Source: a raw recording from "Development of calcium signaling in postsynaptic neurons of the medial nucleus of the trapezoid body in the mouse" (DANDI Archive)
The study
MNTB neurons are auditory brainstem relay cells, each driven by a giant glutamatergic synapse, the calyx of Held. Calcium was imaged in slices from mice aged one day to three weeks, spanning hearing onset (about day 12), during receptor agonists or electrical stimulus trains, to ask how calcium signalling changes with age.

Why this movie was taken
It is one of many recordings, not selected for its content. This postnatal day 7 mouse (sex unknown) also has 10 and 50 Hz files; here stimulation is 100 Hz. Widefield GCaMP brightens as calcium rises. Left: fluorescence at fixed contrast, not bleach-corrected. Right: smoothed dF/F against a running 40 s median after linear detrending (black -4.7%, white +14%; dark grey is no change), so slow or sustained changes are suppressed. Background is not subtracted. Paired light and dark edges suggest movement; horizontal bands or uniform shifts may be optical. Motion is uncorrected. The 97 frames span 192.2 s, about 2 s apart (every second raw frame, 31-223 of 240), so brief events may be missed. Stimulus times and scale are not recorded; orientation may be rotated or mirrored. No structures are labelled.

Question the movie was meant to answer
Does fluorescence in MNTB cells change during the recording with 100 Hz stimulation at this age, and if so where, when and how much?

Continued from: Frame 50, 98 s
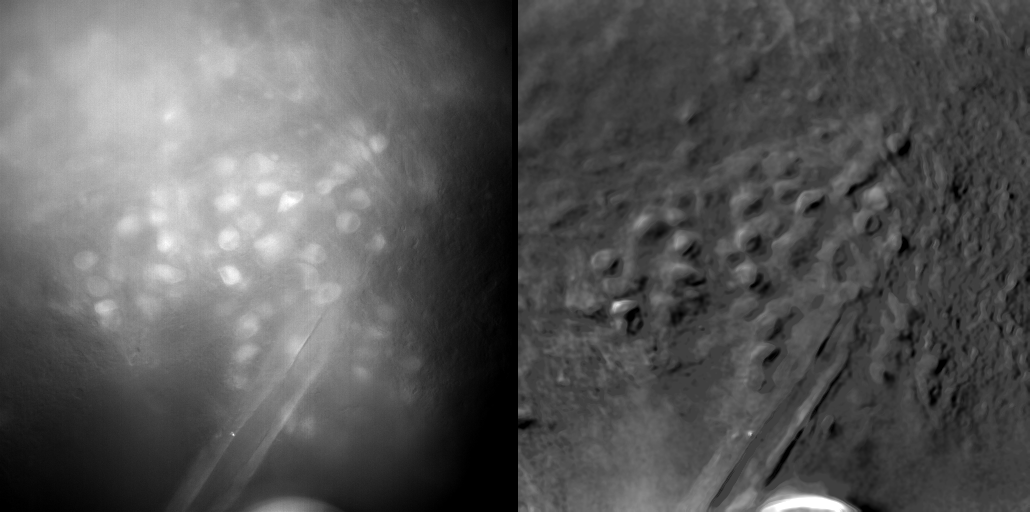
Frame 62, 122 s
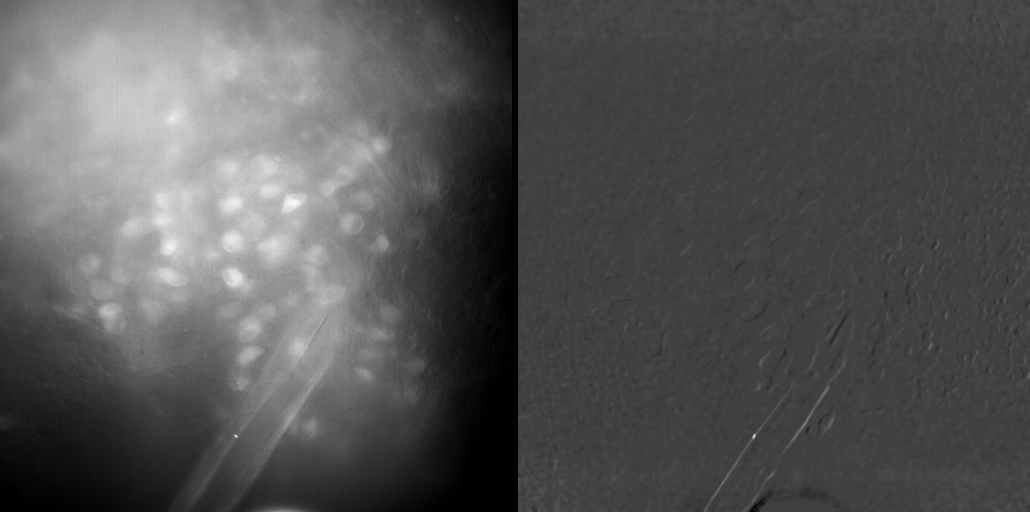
The strongly driven MNTB neuron finishes clearing its calcium. Followed as the tissue moves, its extra brightness over the surroundings falls to less than a third of the peak by 102 s, about a sixth by 104-106 s, and is essentially gone by 112 s. Pumps, exchangers and buffers working over several seconds could do this, although the uncalibrated indicator and the moving tissue prevent a firm clearance rate. The neuron does not fire a second detectable transient, and no neighbour follows with a whole-soma rise, so the response ends without a late wave of activity or a delayed store-release phase.

The fading somatic relief, gradual to 110 s and nearly complete by 118 s, is not calcium recovery across the nucleus. The cells and pipette are relaxing back toward where they were before the jump, covering nearly half of the distance in the nucleus by 122 s as the bright disc shrinks, while the running baseline also catches up with the changing position. That baseline could hide a sustained rise, but raw brightness stays at or slightly below its level before the response.

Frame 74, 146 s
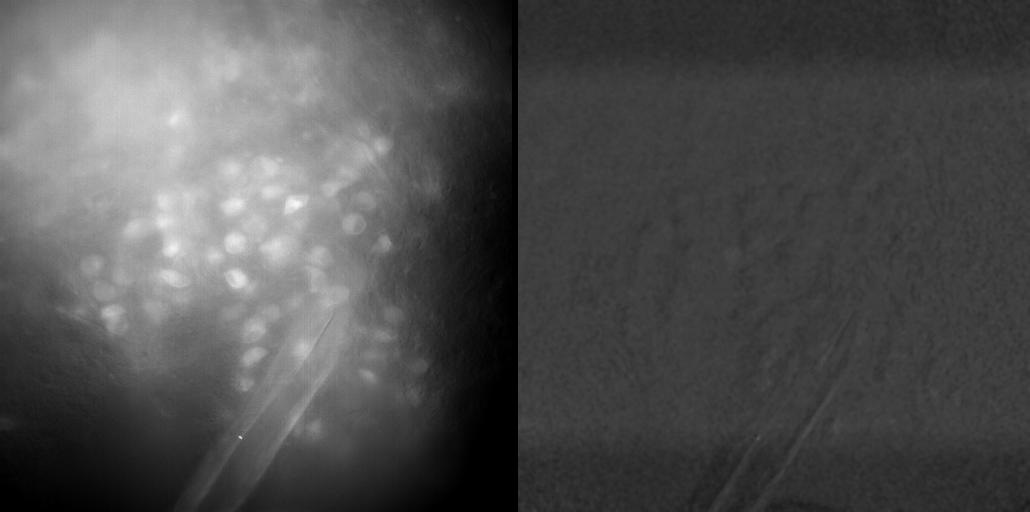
The MNTB neurons stay near resting calcium from 122 to 146 s. No soma fills with a dF/F rise, and the neuron driven at 92 s does not fire a second detectable transient. Raw somatic brightness also holds roughly steady, so there is no clear sustained load hidden by the running baseline. The evoked response has therefore left no after-discharge or lasting calcium build-up in these somata.

The slice keeps relaxing toward its position before the 94 s jump and by 146 s has covered most of the distance. Lower neurons beside the pipette travel back with it by about twice as much as tissue on the far side of the nucleus, in line with their larger displacement, while the bright disc shrinks out of view. This slow strain evokes no visible calcium entry. The faint, soft dark patches over many somata at 146 s probably reflect a slight shift or focus change. The far margins lighten at 138 s and darken at 146 s across cell-poor tissue, as in the earlier optical fluctuations.

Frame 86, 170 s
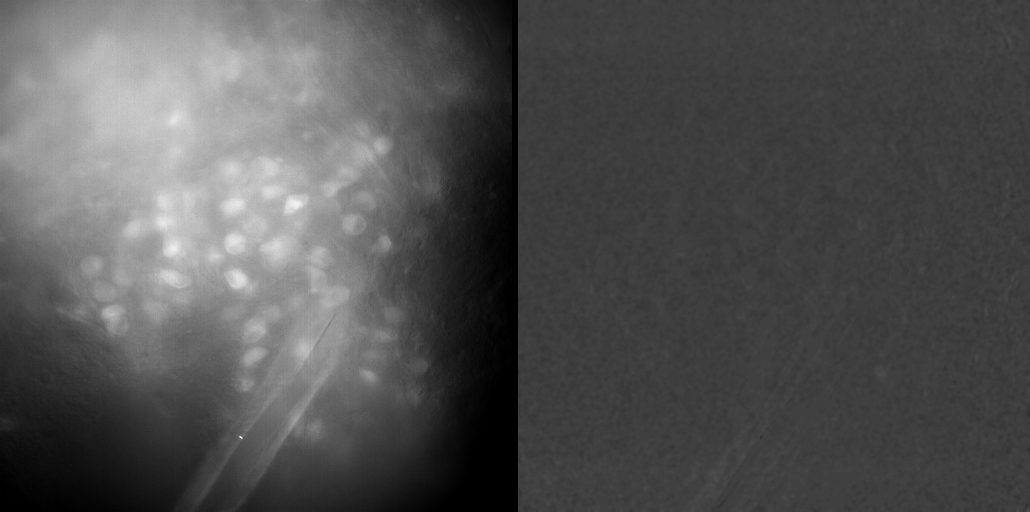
Most MNTB neurons remain near resting calcium, but one soma beside the pipette shaft, on the side toward the darker slice edge, shows a weak, sustained lightening. From 162 to 170 s it is evenly about 1-2% above baseline, without the dark counterpart that a simple sideways shift produces. The ringed soma near the pipette-tip side is even fainter. A small calcium load, from a little spiking or spontaneous release at its calyx, could last this long if entry continued or clearance was slow. However, it is far weaker than the 92 s response, follows a tissue shift, and has no clear change in raw brightness, so refocusing or a baseline offset is at least as likely.

Somatic rims and pipette edges nearly vanish at 154 s, sharpen at 158 s and fade again by 170 s, so displacement continues without recruiting the nucleus. The far margins' roughly 2-3% dip at 162 s is gone by 166 s, like the earlier optical fluctuations.

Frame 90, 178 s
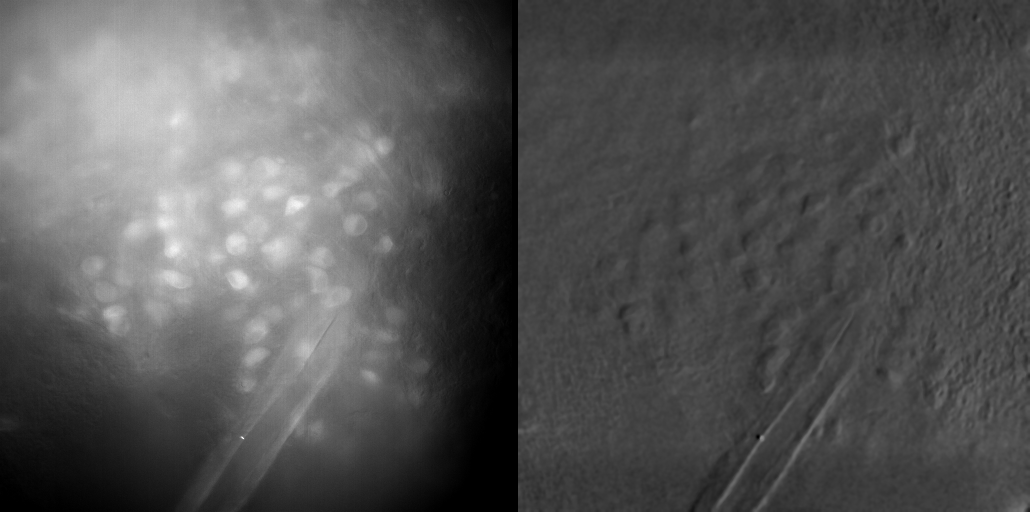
The MNTB neurons still show no calcium response: as the tissue shifts again from 174 to 178 s, no soma fills with a dF/F rise. The somata develop dark faces on one side and lighter faces on the other, and the pipette edges and the coarse texture of the darker slice edge sharpen in step. In the raw fluorescence, cells and pipette move slightly in the same direction, so this is probably displacement of the whole preparation more than local pulling by the pipette.

The weakly lightened soma beside the shaft is nearly level with its surroundings by 172 s, then returns as a light patch paired with a dark one. That weakens the small calcium load considered at 170 s and favours movement or refocusing. The shift is much smaller than the jump at 94-96 s and, like the slow relaxation after it, evokes no visible calcium entry. The far margins lighten at 176 s and darken at 178 s, like the earlier optical fluctuations.

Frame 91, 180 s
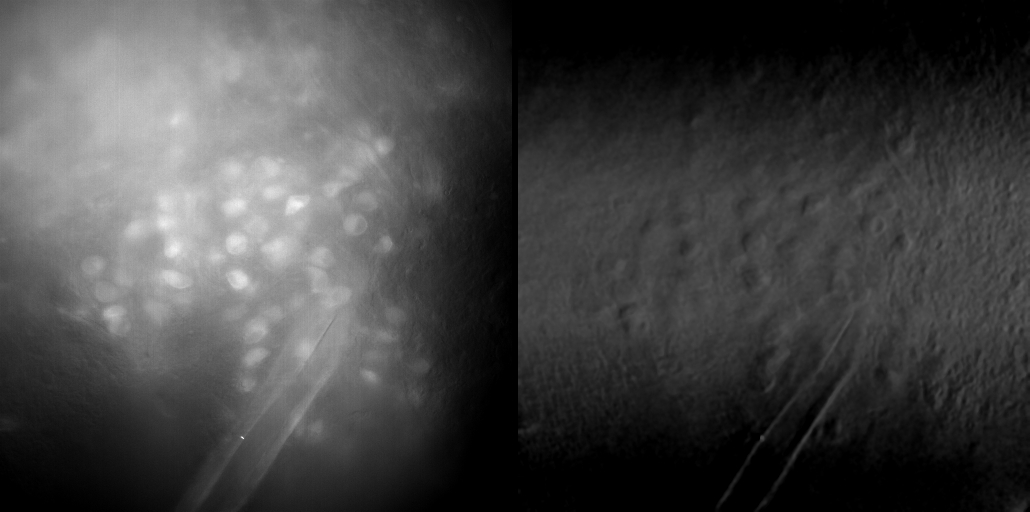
The MNTB neurons remain near resting calcium through the deepest signal loss at the margins so far. Within 2 s, dF/F far above and below the nucleus falls to about -5% or lower, while the strip holding most principal neurons stays near baseline and no soma there brightens or dims as a whole. Stronger calcium extrusion is an unlikely cause: it should appear in cells that had first loaded calcium, yet cell-poor tissue, pipette and lower neurons darken together, more so with distance from the strip. Activity-driven swelling can alter light scattering, but usually over several seconds. This fits the earlier light or exposure fluctuations.

The light and dark faces on somata barely change from 178 s, so the tissue has probably held its displaced position. The patch beside the shaft keeps its dark partner, again favouring displacement. A weak response in the darkened lower neurons could be masked, but nothing suggests the calyces have driven the nucleus as a group.

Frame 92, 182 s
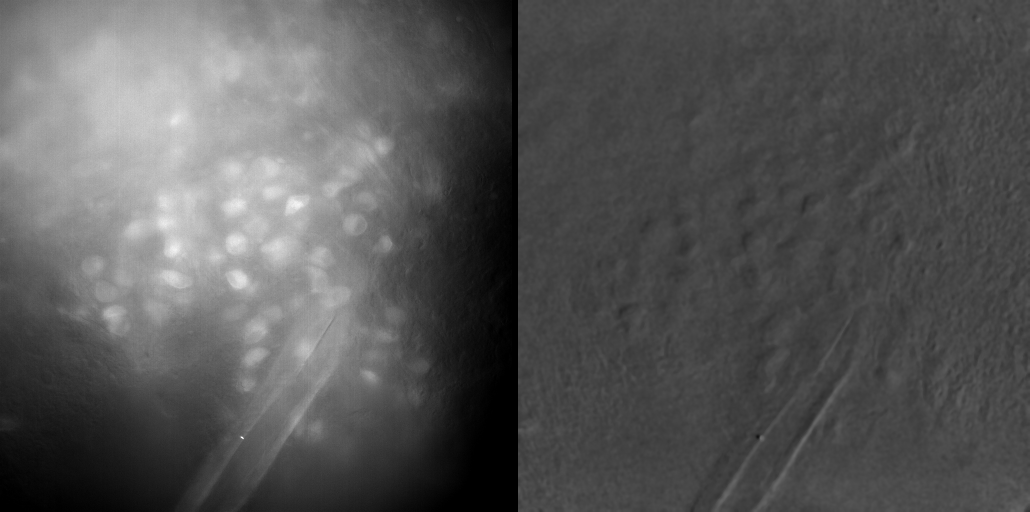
The MNTB neurons remain near resting calcium, and the lower neurons, whose signal was hidden by the 180 s darkening, can now be judged again. dF/F at the far margins recovers from about -5% or lower to roughly baseline within 2 s, and no lower soma emerges as a filled, bright cell. A calcium load lasting more than a couple of seconds, like the one in the lone neuron at 92-96 s, should still be visible there; a weaker or briefer response could have been missed. Because cell-poor tissue, neuropil and pipette recover together, a light or exposure change still explains this better than pumps restoring calcium in individual cells.

The faces on the somata soften slightly but persist, and the patch beside the shaft keeps its dark partner. The speck on the pipette now has a paired dark spot, so the pipette has probably shifted slightly, without visible calcium entry in nearby neurons.

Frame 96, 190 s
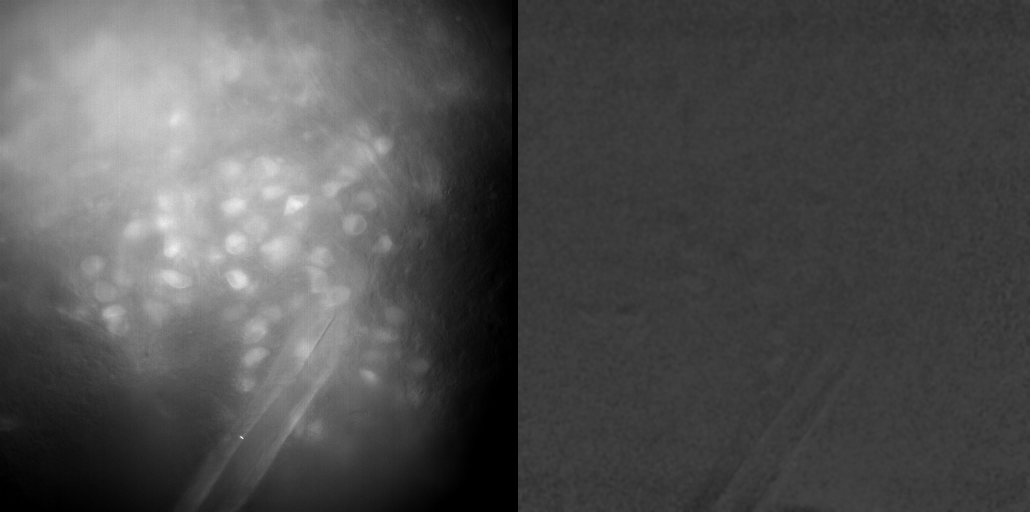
The MNTB neurons stay near resting calcium from 182 to 190 s. As the light and dark faces on the somata vanish by 184 s, no filled, bright cell is left behind. The patch beside the shaft disappears along with the pipette edges and the relief at the slice edge, so it was probably displacement rather than the small calcium load considered at 170 s. A calcium load in one neuron should outlast a shift shared with glass. The preparation has probably slipped back toward its earlier position, although baseline updating could contribute.

The far margins lighten by less than 1% at 188 s and lose this by 190 s, again without any soma responding. The 92-96 s rise, with its one strongly driven soma, remains the only convincing response. No second round of activity has followed it, and the neurons show no sustained or shared calcium build-up, although transients between frames could have been missed.

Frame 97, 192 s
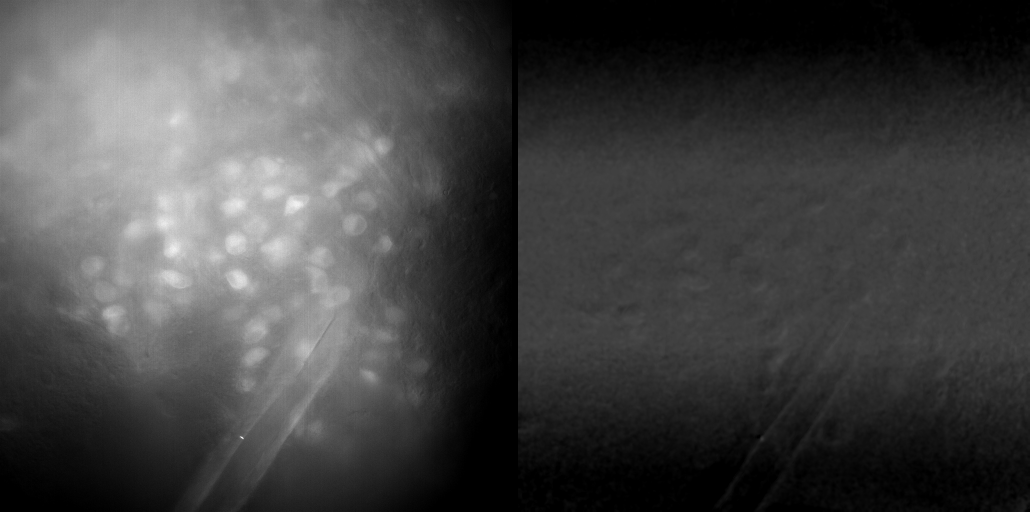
The MNTB neurons end the movie near resting calcium, with no soma filling or separating from its neighbours. Far above and below the nucleus, dF/F falls within 2 s from slightly below baseline to the display floor, near -5%, while the strip holding most principal neurons lightens very slightly, somata and neuropil alike. Pumps and exchangers could not produce this, because cell-poor tissue and the pipette darken with the lower neurons and no calcium load immediately preceded it, so a light or exposure change still fits best. A weak response in those lower neurons could be masked.

Faint somatic relief returns together with the pipette edges, the paired speck and a light patch on a soma beside the shaft, which again supports slight displacement.

Over the whole movie, one response stands out: the diffuse rise centred on the nucleus at 92-96 s, with one soma reaching about 15% above rest. Its timing, shared with other recordings of the study, makes the 100 Hz train the likely cause. Other somata added little calcium signal of their own, and brief responses between frames could have been missed.

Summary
MNTB principal neurons each receive a calyx of Held. Its glutamate can drive calcium entry through voltage-gated channels and glutamate receptors, and pumps, exchangers and buffers then clear it. At postnatal day 7, before hearing onset, these neurons stayed near their baseline GCaMP signal until 90 s. At 92 s fluorescence rose across the field, most strongly in the principal-cell region near the pipette tip. It peaked at 94 s, held through 96 s and was near baseline by 98 s. One soma rose further, to about 15% above rest, kept about 5% at 98 s and was level with its surroundings by about 112 s. Other somata gained about as much as the tissue around them, and nothing fired again visibly.

The preparation jumped by about half a cell width between 92 and 96 s, after the calcium rise had begun, as a bright disc, probably a gas bubble, came into view. It then relaxed most of the way back by 146 s. Irregular brightening or dimming above and below the nucleus (for example 4, 14, 30, 42, 46, 82, 180 and 192 s) was mirror-symmetric and spared most principal neurons, so it was probably optical. The apparent responses beside the pipette at 50 s and 162-170 s did not hold up.

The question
Yes, fluorescence changes once, at 92-96 s. The field over the nucleus rises on average by about 6-8%, reaching about 10% near the pipette tip, and one in-focus soma by about 15%, roughly 5% of its brightness beyond what the tissue around it gained. Background was not subtracted, so these values understate the true calcium signal. Frames at 40, 74, 122 and 170 s show the usual quiet state.

Stimulus times are not stored, but five other recordings, at 50 and 100 Hz and from P7 to P15, rise at the same point of the recording, some weakly. The 100 Hz train is therefore the likely cause. How much of the diffuse rise comes from axons, calyces, dendrites or out-of-focus somata cannot be told, and its very abrupt end may include an optical part. The brightest soma reached the display ceiling, so its response is unknown.

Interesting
1. The response was mostly diffuse, with one strongly driven soma. The train may have recruited few calyces, or many immature inputs may have transmitted too weakly at 100 Hz to load the cell body. I am fairly confident of the pattern and of the timing, less of the cause. Glutamate-receptor block, tetrodotoxin and cell-attached recording during imaging would separate presynaptic from postsynaptic calcium and recruitment from transmission failure.

2. The driven soma cleared over several seconds while the diffuse signal was gone within about 2 s. A larger somatic load or slower extrusion could explain this, as could small, quickly cleared signals in axons and neuropil. Confidence is moderate, because the tissue moved and refocused during the decay. Confocal imaging of soma and calyx with a calibrated indicator would test it.

3. Some somata look ringed and others evenly filled, and the driven soma was an evenly filled one beside a ringed one that rose no more than its surroundings. Rings could mean that GCaMP is excluded from the nucleus; filled cells could have nuclear indicator, higher calcium or a different focal depth. Confidence is low. Confocal stacks with a nuclear dye, a ratiometric calcium indicator and viability staining could separate these.

